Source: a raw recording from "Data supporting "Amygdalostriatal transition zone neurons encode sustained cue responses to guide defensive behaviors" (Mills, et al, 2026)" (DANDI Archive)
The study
The authors image Drd1a- or Drd2-expressing neurons of the amygdalostriatal transition zone (ASt), between the amygdala and the tail of the striatum, in freely moving mice. They ask how these neurons represent reward and threat cues and how this relates to defensive behaviour.

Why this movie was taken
It is one trial (imaged trial 3 of 30) from an unpaired control, male Drd1a-Cre mouse K036, for comparison with mice trained on reward and shock tones. The tone is the counterpart of the shock tone; it starts at 8.7 s and nominally lasts 10 s. Shock or reward deliveries are not logged; no reward-port entry was detected. Head-mounted one-photon Miniscope; the calcium indicator (unnamed) brightens with activity. Left: fluorescence, mostly out-of-focus glow. Right: local change from each pixel's baseline (30th percentile of the clip), smoothed, diffuse background subtracted; active cells are bright spots, paired light and dark edges are residual motion. 140 frames over 28.07 s, about 0.2 s apart, each averaging 3 raw frames. Motion-corrected by the authors, cropped and enlarged; fixed contrast, no bleaching correction. Scale unknown; the view may be rotated or mirrored. The mouse itself is not shown.

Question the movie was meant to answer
Does activity in Drd1a-expressing ASt neurons change around a tone that predicts neither shock nor reward, and if so, in which cells and when?

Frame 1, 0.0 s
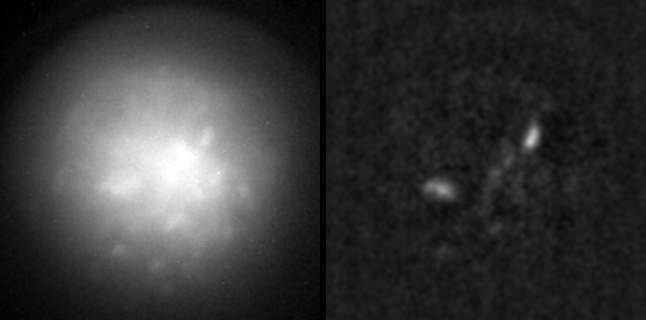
The Drd1a-expressing neurons of the ASt, probably striatal-type GABAergic projection cells, carry a calcium indicator that brightens when spiking opens voltage-gated channels and calcium enters the soma. In striatum generally, such neurons are held near a hyperpolarised rest by potassium currents and fire only when enough cortical, thalamic or amygdalar excitation converges, with dopamine acting through D1 receptors to raise excitability and strengthen active synapses. Sparse activity is therefore expected. In this unpaired control the coming tone should predict nothing, so it tests whether sound alone, or its novelty or salience, can recruit these cells without a learned association.

Nearly nine seconds before the tone, the population is mostly quiet but not silent. Two sources already stand well above their own baselines: a compact, elongated one and a broader, dimmer one some distance away, whose uneven outline could mean two overlapping cells. A faint string of signal between them may be weakly active cells, out-of-focus somata or neuropil. Neither bright source has the paired light and dark edges of motion, so both probably reflect real calcium elevation. This activity is ongoing, perhaps tied to movement or internal state, and we cannot tell whether these transients are rising or decaying.

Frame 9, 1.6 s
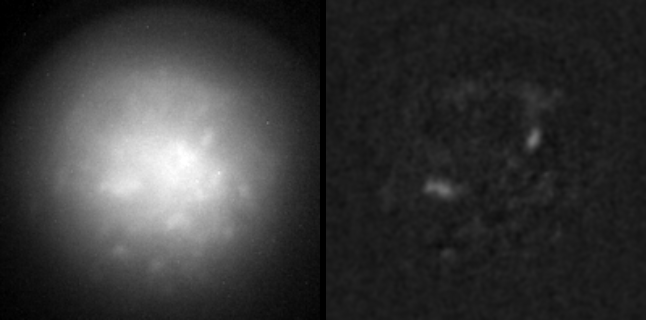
Both active sources are coming down from calcium transients that began before the clip, which settles the earlier uncertainty about direction. The compact cell hardly dims until 0.6 s, then loses about half its signal in the next second, while the broader source fades steadily to roughly two-thirds. The compact cell was therefore probably still firing, or near its peak, for the first moments, and then stopped or slowed: pumps and exchangers, with help from buffers, probably clear calcium from the soma as the indicator releases it. The decay outlasts the spikes and cannot time the end of firing precisely. The broader source keeps an uneven, two-lobed outline as it dims, so two adjacent cells remain possible.

The faint string between them falls to roughly half by 0.6 s and is mostly gone by 1.6 s. It fades alongside the two sources rather than flashing, so it was probably weak activity or neuropil glow tied to the same pre-clip event. A diffuse patch appears beside the compact cell by 1.4 s, with a fainter band nearby. Its blurred form suggests neuropil, out-of-focus cells or imperfect background subtraction. No new, sharply defined cell has switched on; this is pre-tone activity.

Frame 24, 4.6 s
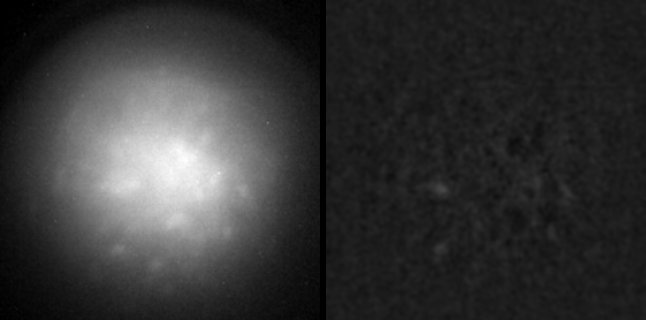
The population is returning to near rest, but its cells do so on different schedules. The compact cell loses its remaining calcium signal, down to a trace at 3.2 s and indistinguishable from background by 3.6 s, as expected if it stayed silent while calcium was cleared. The broader source falls more slowly, leaving a small residue at 4.6 s. Its two lobes fade in near proportion, apart from a brief difference around 4.6 s when the tissue shifts slightly. Shared timing fits one cell with an uneven outline, but two neighbours that had fired together would fade in the same way. The slower fall may reflect occasional further spikes or a larger calcium load.

Meanwhile, weak, soft-edged patches appear between and beyond these sources. One emerges near the compact cell at 2.6 s, and two more join it by 3.2 s; all have largely faded by 4.0 s. They are probably brief, weak activity in out-of-focus somata or neuropil, staggered rather than a synchronous burst. The diffuse patch noted earlier beside the compact cell is also gone. With the tone still four seconds away, this turnover is spontaneous or behaviour-linked background.

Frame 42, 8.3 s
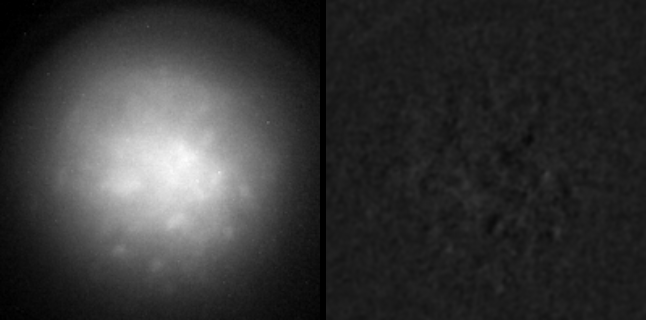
The Drd1a-expressing population reaches near rest just before the tone, after a brief, weak flurry. The broader source loses its residue by about 5.9 s, so its calcium has largely cleared. A small, dim spot some distance from it lingers to about 6.5 s, then fades.

Around 6.5 s several soft patches appear together, but dark edges and streaks accompany them, so tissue motion probably contributes and this is weak evidence for a synchronous burst. Two signals are more credible because they remain at 7.1 s, when the motion pattern has eased: a compact spot, probably a cell body, and a broader, blurred patch that could be out-of-focus cells or neuropil. Both weaken by 7.7 s and are nearly lost at 8.3 s, consistent with small calcium transients from little firing, perhaps linked to movement, though the mouse is not shown.

With the tone 0.4 s away, no strong transient is under way, which gives a fairly clean reference for any sound-evoked rise. Further suppression would be hard to see from this low level.

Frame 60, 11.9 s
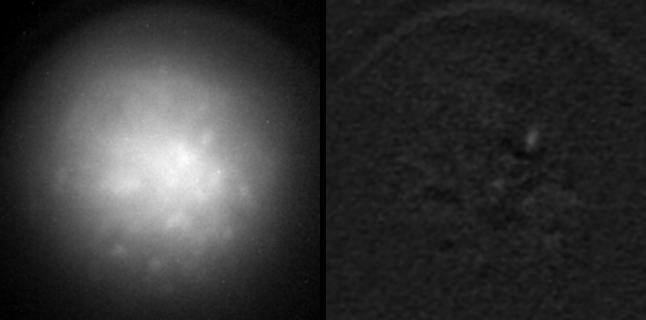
The Drd1a-expressing population does not respond to the tone as a group, but the compact cell that was active at the start of the clip fires weakly twice in the first three seconds. It brightens at 9.1 s, about 0.4 s after onset, to roughly a third of its starting signal, and has mostly faded by 9.7 s. It brightens again at 11.3 s, peaks at 11.5 s near half its starting signal, and is already falling at 11.9 s. Both rises have the cell's own outline and appear in raw fluorescence, so they are probably small calcium transients from a few spikes. A dark flank and an arc at the field edge accompany the second, but a shift of the tissue alone would not reproduce it.

The first rise is early enough to be a sound response; in the neighbouring tail of the striatum, sound-driven D1 neurons respond within tens of milliseconds (PMC9532017). One small event in one trial cannot establish that. The second comes 2.8 s into an unchanging tone, and tracked body speed has roughly doubled since about 10 s, so movement or arousal could equally drive it.

Elsewhere signals are weaker. One small spot lights at 8.7–8.9 s and returns near 10 s with a patch at a site already active before the tone; another flashes at 10.9–11.1 s. They resemble pre-tone fluctuations.

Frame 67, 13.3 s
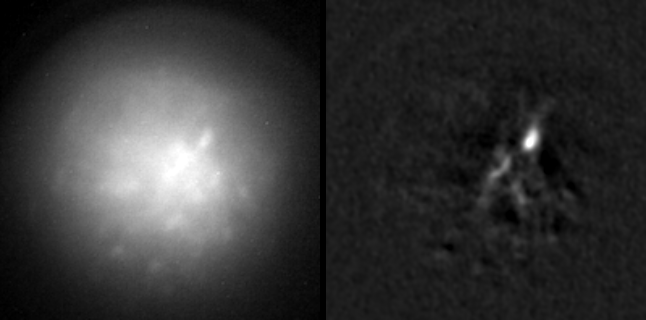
The compact Drd1a-expressing cell fires a strong burst about 4.5 s into the tone: it goes from rest at 12.9 s through a first rise at 13.1 s to very strong signal at 13.3 s. This is its third and by far largest rise since the tone began, and it exceeds the signal the cell had at the start of the clip. So fast a rise suggests a burst of spikes loading the soma with calcium. The raw fluorescence brightens at the same place, and the arc at the field edge has faded, so real calcium entry is likely.

Winding strands beside it rise in step, perhaps active dendrites, neuropil or out-of-focus cells between vessels. Dark flanks leave room for tissue motion or over-subtraction of spreading glow, so these are not countable cells.

The cell's small transient of 11.5 s had cleared by about 12.5 s, so the burst starts from rest. The long lag argues against a simple onset response. Tracked body speed averages 127 camera pixels per second around this burst (12.6–14.0 s), the fastest stretch so far; movement, arousal or an unlogged event could have driven it.

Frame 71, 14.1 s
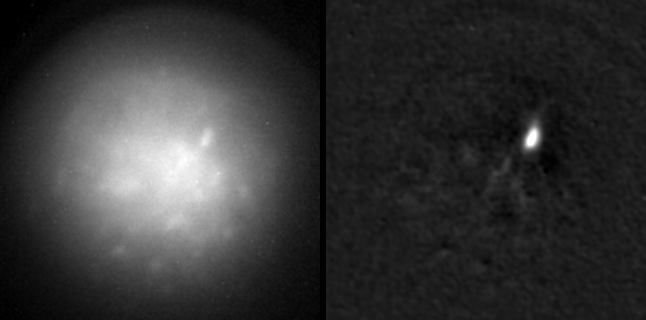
The compact Drd1a-expressing cell keeps its calcium high, while the activity around it subsides. Its signal peaks at about 13.5 s and is still very strong at 14.1 s, 5.4 s into the tone. The core is at the ceiling of the change display, but the raw fluorescence is not: there the cell has lost only about a sixth of its rise by 14.1 s. That slow start to the decline suggests that a few spikes continued after the main burst, although slow clearance or a near-saturated indicator would also flatten the peak. The cell stays distinct in raw fluorescence after the surrounding pattern has eased, so real calcium entry is well supported. A short taper at one end may be a proximal dendrite.

The neighbouring strands peak near 13.5 s and are mostly gone by 14.1 s, and the dark flanks fade with them. This decline does not follow the bright cell. That weakens the idea that the strands are its dendrites and favours brief tissue displacement, or a diffuse neuropil glow patterned by vessels and background subtraction. The only convincing recruitment is therefore one cell, not an ensemble.

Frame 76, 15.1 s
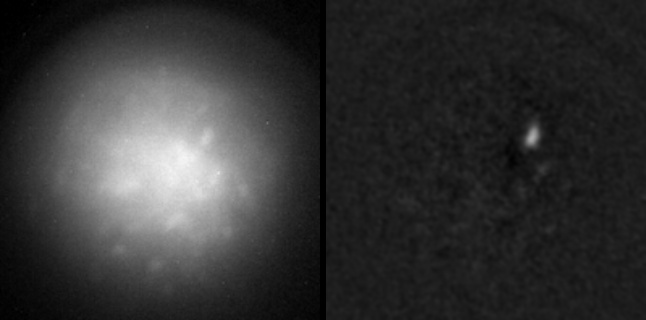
The compact Drd1a-expressing cell is now clearing its calcium: its signal drops below the display ceiling by about 14.5 s and falls smoothly to roughly 60% of that ceiling by 15.1 s, with no fresh upward step. Firing has probably stopped or slowed sharply, leaving pumps and exchangers to remove calcium while the indicator unbinds it. From 14.3 s the signal halves in about a second, close to this same cell's decay early in the clip. One burst with a short tail of spikes explains this better than sustained firing. The tone is nominally still on, 6.4 s in, so this cell does not track its duration.

The neighbouring strands are gone by about 14.5 s while the cell remains bright, further evidence that they were not its dendrites. A faint patch appears beside it by 14.9 s, but the dark flank has switched sides, so slight tissue displacement is likelier than a newly recruited cell.

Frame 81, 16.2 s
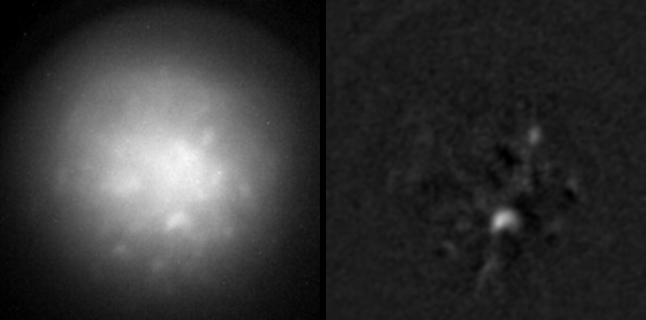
A second Drd1a-expressing source switches on while the compact cell is still clearing its calcium, so activation during this tone is staggered rather than synchronous. From only a vague glow at 15.8 s, the new source rises clearly at 16.0 s and strongly by 16.2 s, about 7.3–7.5 s into the tone. Such a steep rise suggests a spike burst opening voltage-gated calcium channels. The raw fluorescence brightens at the same place, and the signal keeps growing as the field-edge arc and streaks of motion fade, so real calcium entry is likely. Its crescent outline may be a soma partly shadowed by a vessel or cut by background subtraction; the faint strand beyond it could be a dendrite or displaced tissue.

The compact cell keeps fading without a fresh rise, supporting one earlier burst. The smaller paired light and dark patches are probably motion. Tracked body speed is low around this rise, about 50 camera pixels per second and close to pre-tone values, so running does not explain it. A head movement, arousal or an unlogged event could still drive it, as could a late effect of sound.

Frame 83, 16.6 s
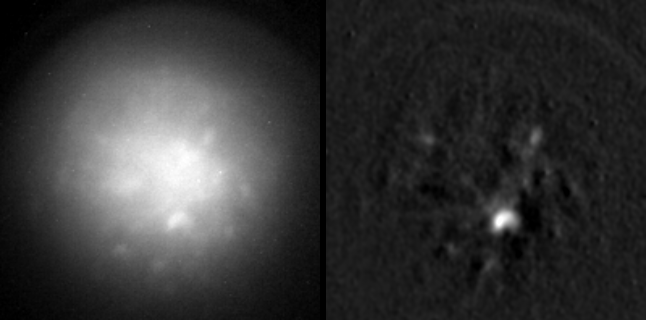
The second Drd1a-expressing source is still gaining calcium 7.9 s into the tone, probably because its burst continues or the indicator is still catching up with the last spikes. Its signal climbs clearly by 16.4 s, then only a little more by 16.6 s, when its brightest part has reached the display ceiling; the raw fluorescence, which is not saturated there, shows the same slowing of the rise. The field-edge arc and a dark flank strengthen at 16.6 s, however, so displacement may exaggerate the latest gain and its lopsided crescent.

The strand beyond it brightens with the source to about 16.4 s and is still present at 16.6 s. Shared timing would suit a dendrite, but it also rises with the motion pattern, so displaced tissue remains possible. The compact cell remains a dim residue with no fresh rise, consistent with slow calcium clearance. A weak patch emerges far from both cells by 16.6 s, where a small spot lit around tone onset; it could be a little firing, but it appears with the motion streaks, so it needs to persist before counting as recruitment.

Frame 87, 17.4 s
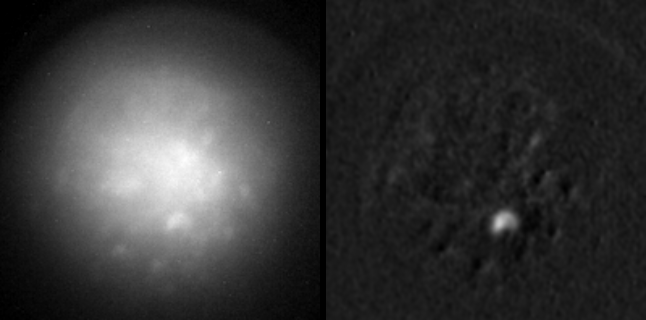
The second Drd1a-expressing source passes its peak and begins clearing calcium while the tone is nominally still on, so its firing, like the compact cell's, does not appear to track the sound's duration. Its signal peaks at 16.6 s, is already lower at 16.8 s and falls smoothly to roughly two-thirds of its maximum by 17.4 s. Its burst has probably ended or slowed, leaving pumps and exchangers to remove calcium from the soma.

The crescent keeps its shape while the dark flank and surrounding haze weaken, so displacement alone is a poor explanation for it; a vessel shadow, subtraction, or two touching cells remain possible. The compact cell fades to a trace without reactivating.

The distant weak patch lasts to about 17.0 s and is much weaker by 17.4 s. It fades with the motion pattern, so it is at best a very small transient. No further cell is convincingly recruited.

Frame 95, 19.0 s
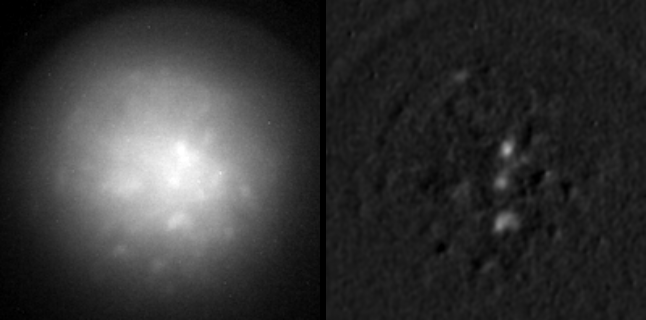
Two Drd1a-expressing sources, probably cell bodies, switch on together around the end of the tone, the nearest thing to coordinated recruitment so far. They are silent at 18.4 s and distinct by 18.8 s; by 19.0 s the brighter one holds while its dimmer neighbour still gains calcium. The brighter one also stands out in raw fluorescence, which favours a real spike burst. The dimmer one lies where a spot flashed at 10.9 s. The nominal offset at 18.7 s falls within this rise, so a response to tone offset is possible, but motion streaks and the field-edge arc return at the same moment. Tracked body speed also roughly doubles at about this time, so movement, arousal or an unlogged event could equally drive firing, and displacement may exaggerate the dimmer source. A faint spot near the field edge at 19.0 s is weaker evidence.

The second source keeps clearing calcium slowly, without a fresh rise. Its outline stays notched whether the tissue is stiller, at 18.4 s, or shifted, at 19.0 s, so displacement is unlikely to be what cuts the crescent.

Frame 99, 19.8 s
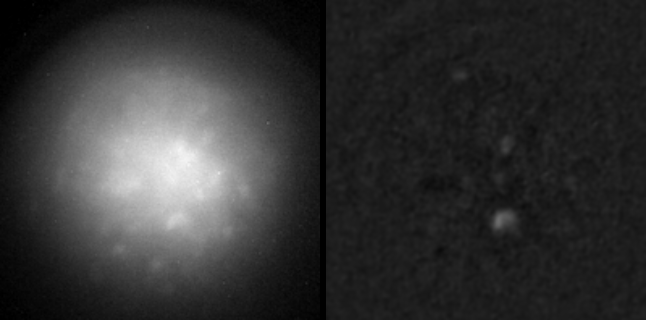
The paired Drd1a-expressing sources lose their signal almost as quickly as they gained it, so their recruitment around tone offset was brief and probably reflects a few spikes in each. The brighter one starts falling by 19.2 s and is about a fifth of its peak at 19.8 s, while its neighbour is nearly gone. The compact cell's small transients earlier in the tone also halved within about half a second, so this speed suits a small calcium load and is not in itself a sign of motion. Tissue displaced by a similar amount near 17.6 s did not light the brighter site. Real, nearly simultaneous transients are therefore likely, although displacement may have inflated the dimmer source. Tracked body speed stays high, so movement remains as plausible a trigger as tone offset.

The faint spot near the field edge deserves more credit than I gave it: it dims only gradually and remains after motion settles, as weak calcium entry would.

The crescent source loses about another quarter of its signal in this interval and is near 30% of its peak, about 3 s on. Its decline has slowed with time; a large calcium load, occasional spikes or two overlapping cells could explain this. No new cell switches on in the first second after the tone.

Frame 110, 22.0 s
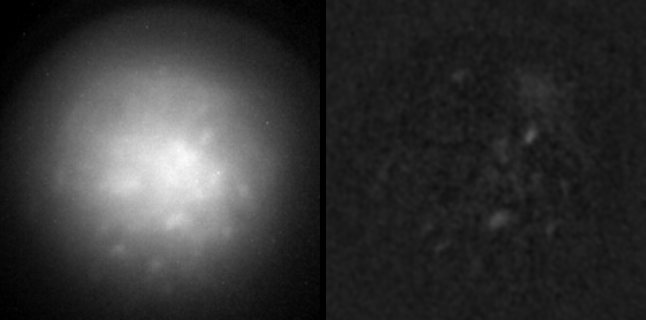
The compact Drd1a-expressing cell fires again about 3 s after the tone should have ended, so activity continues as staggered, single-cell events not confined to the sound. The signal has the place and elongated outline of the cell that burst at 13.3 s. It is absent at 21.2 s, clear by 21.6 s at about half the cell's level at the start of the clip, and slightly dimmer at 22.0 s, consistent with a small spike burst and the start of calcium clearance. The raw fluorescence brightens at the same spot, favouring real calcium entry, although fine mottling elsewhere suggests some tissue motion.

A broad, blurred glow joins it by 22.0 s, probably neuropil or out-of-focus cells rather than a single in-focus soma. The crescent source keeps clearing calcium without a fresh rise, and its outline becomes more oval.

The tone-offset pair is silent by about 20.6 s. The faint spot near the field edge also vanishes, then returns at 22.0 s in exactly the same place. The tissue was displaced differently at its two appearances, so recurrence at one site favours a small real source, although mottling accompanies this return.

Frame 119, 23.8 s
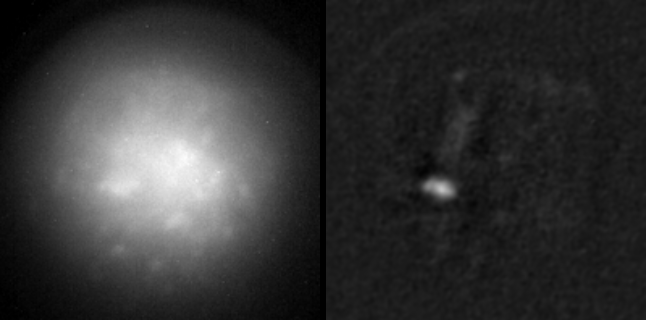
A strong new burst begins about 5 s after nominal tone offset, so the sharpest events are not confined to the sound. The broader, two-lobed Drd1a-expressing source that was active at the start of the clip goes from rest at 23.4 s to very bright by 23.8 s, already above its starting level, as a spike burst loading the soma with calcium would. The raw fluorescence brightens there too, favouring real calcium entry, although dark flanks and a faint edge arc indicate some displacement. The broad strand nearby could be out-of-focus processes, neuropil or shifted tissue; a dendrite is unproven.

Before this, the small source near the field edge, already faint at 22.0 s, peaks near 22.4–22.6 s and stays visible through 23.4 s after the motion mottling clears, supporting a modest calcium transient. The compact cell's small transient is over by about 22.8 s; the slightly dark patch left at 23.2 s resembles its level before the tone, so it is probably the cell at rest, with some motion. The crescent source finally clears almost to baseline. The broad glow spreads sideways and fades, more like neuropil or displacement than one soma.

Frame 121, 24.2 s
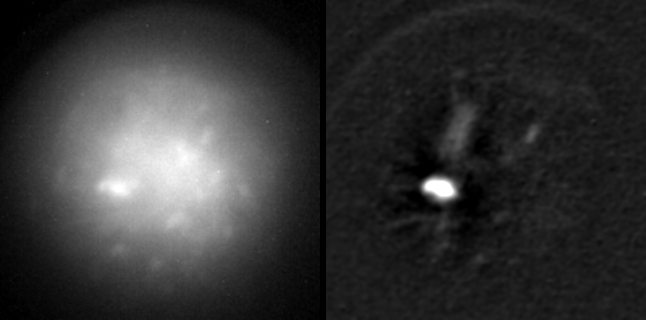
The broader Drd1a-expressing source is still loading calcium 5.5 s after the nominal end of the tone, probably because its spike burst continues or the indicator is still catching up with it. Its signal climbs steeply at each step, and nearly the whole soma is at the display ceiling by 24.2 s, so the true peak is hidden. The raw fluorescence brightens far more at the cell than in the glow around it, which rises only slightly, so local calcium entry is well supported. Tracked body speed also rises from about 23.9 s, so a movement-linked drive is possible.

The broad strand and finer radiating streaks strengthen with the cell, but so do the dark flanks and field-edge arc. Displacement, neuropil or scattered light patterned by vessels therefore remain likelier than visible dendrites; subtraction of the cell's own glow may deepen the flanks.

A small, narrow source some distance away appears at 24.0 s and brightens by 24.2 s. Its place and outline are those of the compact cell, so this is probably another small transient in that cell, nearly together with the broader one, as at the start of the clip. It must outlast the motion to be secure.

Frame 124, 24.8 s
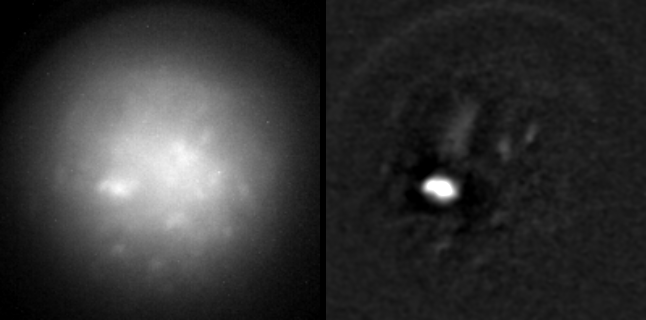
The broader Drd1a-expressing source stops loading calcium and passes its peak, so its burst has probably ended or slowed about 6 s after nominal tone offset. Its core remains at the ceiling of the change display, which hides the turn, but the raw fluorescence peaks at about 24.2–24.4 s, and the less bright lobe, which stays below the limit there, has lost about a sixth of its rise by 24.8 s. Clearance after one burst, with perhaps a few continuing spikes, would fit.

The radiating streaks and broad strand fade while the cell stays bright, which argues that they are not its dendrites and favours displacement or brief neuropil signal.

The compact cell's signal persists through 24.6 s and dims by 24.8 s, outlasting much of the streaking, so a small calcium transient is now more plausible. A softer source beside it emerges faintly at 24.4 s, is clear by 24.6 s and holds at 24.8 s. It lies where the brighter member of the tone-offset pair lit near 19 s, and its rise as the motion pattern eases favours weak, slightly later firing in that cell, but residual displacement is not excluded.

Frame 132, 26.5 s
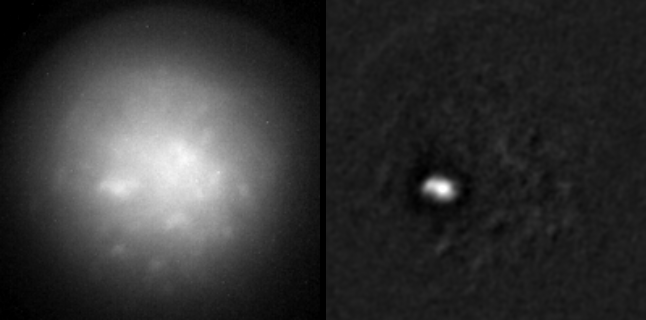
The broader Drd1a-expressing source is now clearing its calcium, so its burst has probably ended or slowed sharply. The saturated area shrinks smoothly from about 24.6 s, and by 26.5 s only a small core is near the display ceiling, with no fresh rise. The decline is gradual, as expected if pumps and exchangers are working through a large calcium load, though a few late spikes could also prolong it.

As the glare falls, the source resolves into a brighter core and a dimmer lobe that fade together, the same two-part outline it had at the start of the clip. This could be one soma with a thick process or partly shadowed by a vessel, or two touching cells. The dark surround persists after the field-edge arc fades and shrinks with the cell, so subtraction of its own glow probably explains more of it than displacement.

The compact cell's small signal is gone by about 25.4 s, while its softer neighbour lingers faintly to 25.8 s, consistent with at most small transients. The broad strand also fades. No new cell is convincingly recruited; the late mottling looks like motion.

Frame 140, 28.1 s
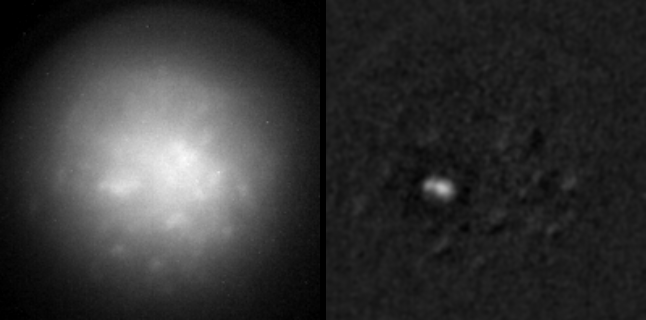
The broader Drd1a-expressing source is still clearing calcium as the clip ends, 9.4 s after nominal tone offset. Its signal leaves the display ceiling and falls smoothly to roughly 70% of it by 28.1 s, with no fresh rise; in raw fluorescence about a third of the peak rise remains. Slow extrusion of a large load after one burst fits best, though occasional spikes could stretch the tail. The core and dimmer lobe lose signal in proportion, so nothing in the decay separates them; one soma with an uneven outline, or two touching cells that fired together, would both look like this.

A soft, round spot across the field is clear by 27.1 s, holds to about 27.5 s and weakens by 28.1 s as motion mottling increases. It is at most a small transient from a few spikes.

Across this trial, strong events hit single sources, late in the tone and again after it, and the compact cell added small transients both during the tone, from 0.4 s after onset, and after it. That argues against a prompt, population-wide response here, but one trial cannot separate weak tone influence from spontaneous or movement-linked firing.

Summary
Striatal-type Drd1a-expressing neurons usually rest hyperpolarised and fire when convergent excitation, tuned by dopamine, is strong enough. Spikes then admit calcium, which is cleared over seconds, so the indicator outlasts the firing. At 0.0 s two sources, a compact cell and a broader one, were already active; both returned to near rest by about 6 s. Tone onset at 8.7 s brought no group response, but the compact cell gave small transients at 9.1 s and 11.5 s, then a strong burst at 13.3 s that cleared by about 18 s. A different source became active at 16.0 s, peaked at 16.6 s and faded until about 23 s. A weak pair near 19 s, around tone offset, was probably real, with the dimmer member partly inflated by motion. The compact cell fired weakly again at 21.6 s and 24.0 s. The broader source fired strongly at 23.8 s and was still clearing at 28.1 s.

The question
The movie answers this partly. Activity does change around the tone, but in individual sources. The compact cell rises weakly 0.4 s and 2.8 s after onset and strongly at 4.6 s (13.3 s); a second source rises at 7.3 s (16.0 s). Both strong events decline before nominal offset. The broader source rises about 5 s after offset. No population-wide response appears. The 9.1 s transient is the only candidate for a prompt sound response. In the neighbouring tail of the striatum, sound-driven D1 neurons respond within tens of milliseconds (PMC9532017), yet neutral tones gave no calcium response in tone-only mice (PMC12139847). Because the compact cell produces similar small events at other times, and it and the broader source were active before the tone, none of this need be caused by sound. Inhibitory responses could be missed near baseline. Tracked body speed was high around the 13.3 s and 23.8 s bursts and the tone-offset pair but low around 16.0 s, so movement may contribute to some events, not clearly to all.

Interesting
1. One compact cell accounts for much of the activity: elevated at 0.0 s, it rises again at 9.1, 11.5, 13.3, 21.6 and 24.0 s. It may be unusually excitable or share behaviour-linked input. Reuse of the site is fairly certain, but its meaning is not. Tracking cells across all 30 trials alongside video, against time-shuffled events, would test it.

2. The compact and broader sources are elevated together at 0.0 s and, with the compact cell only weakly active, at 24 s, but the compact cell's other four events leave the broader source silent. They are not rigidly coupled. Confidence is moderate, as their first onsets preceded the clip. Pairwise correlations over the whole session, with neuropil and motion removed, would test this.

3. Calcium clearance varies with cell and event size. The compact cell's small transients halve in about 0.2–0.6 s and its large ones in 1.1–1.5 s, while the broader source takes 2.3–2.9 s. This could reflect calcium load, buffering, indicator expression, continued spikes or two overlapping cells. The difference is likely real, but the broader source's core clips briefly at its late peak and the cause is unknown. Fitting decays in unsaturated raw data by event size, and two-photon imaging with patch recording in slices, would help.

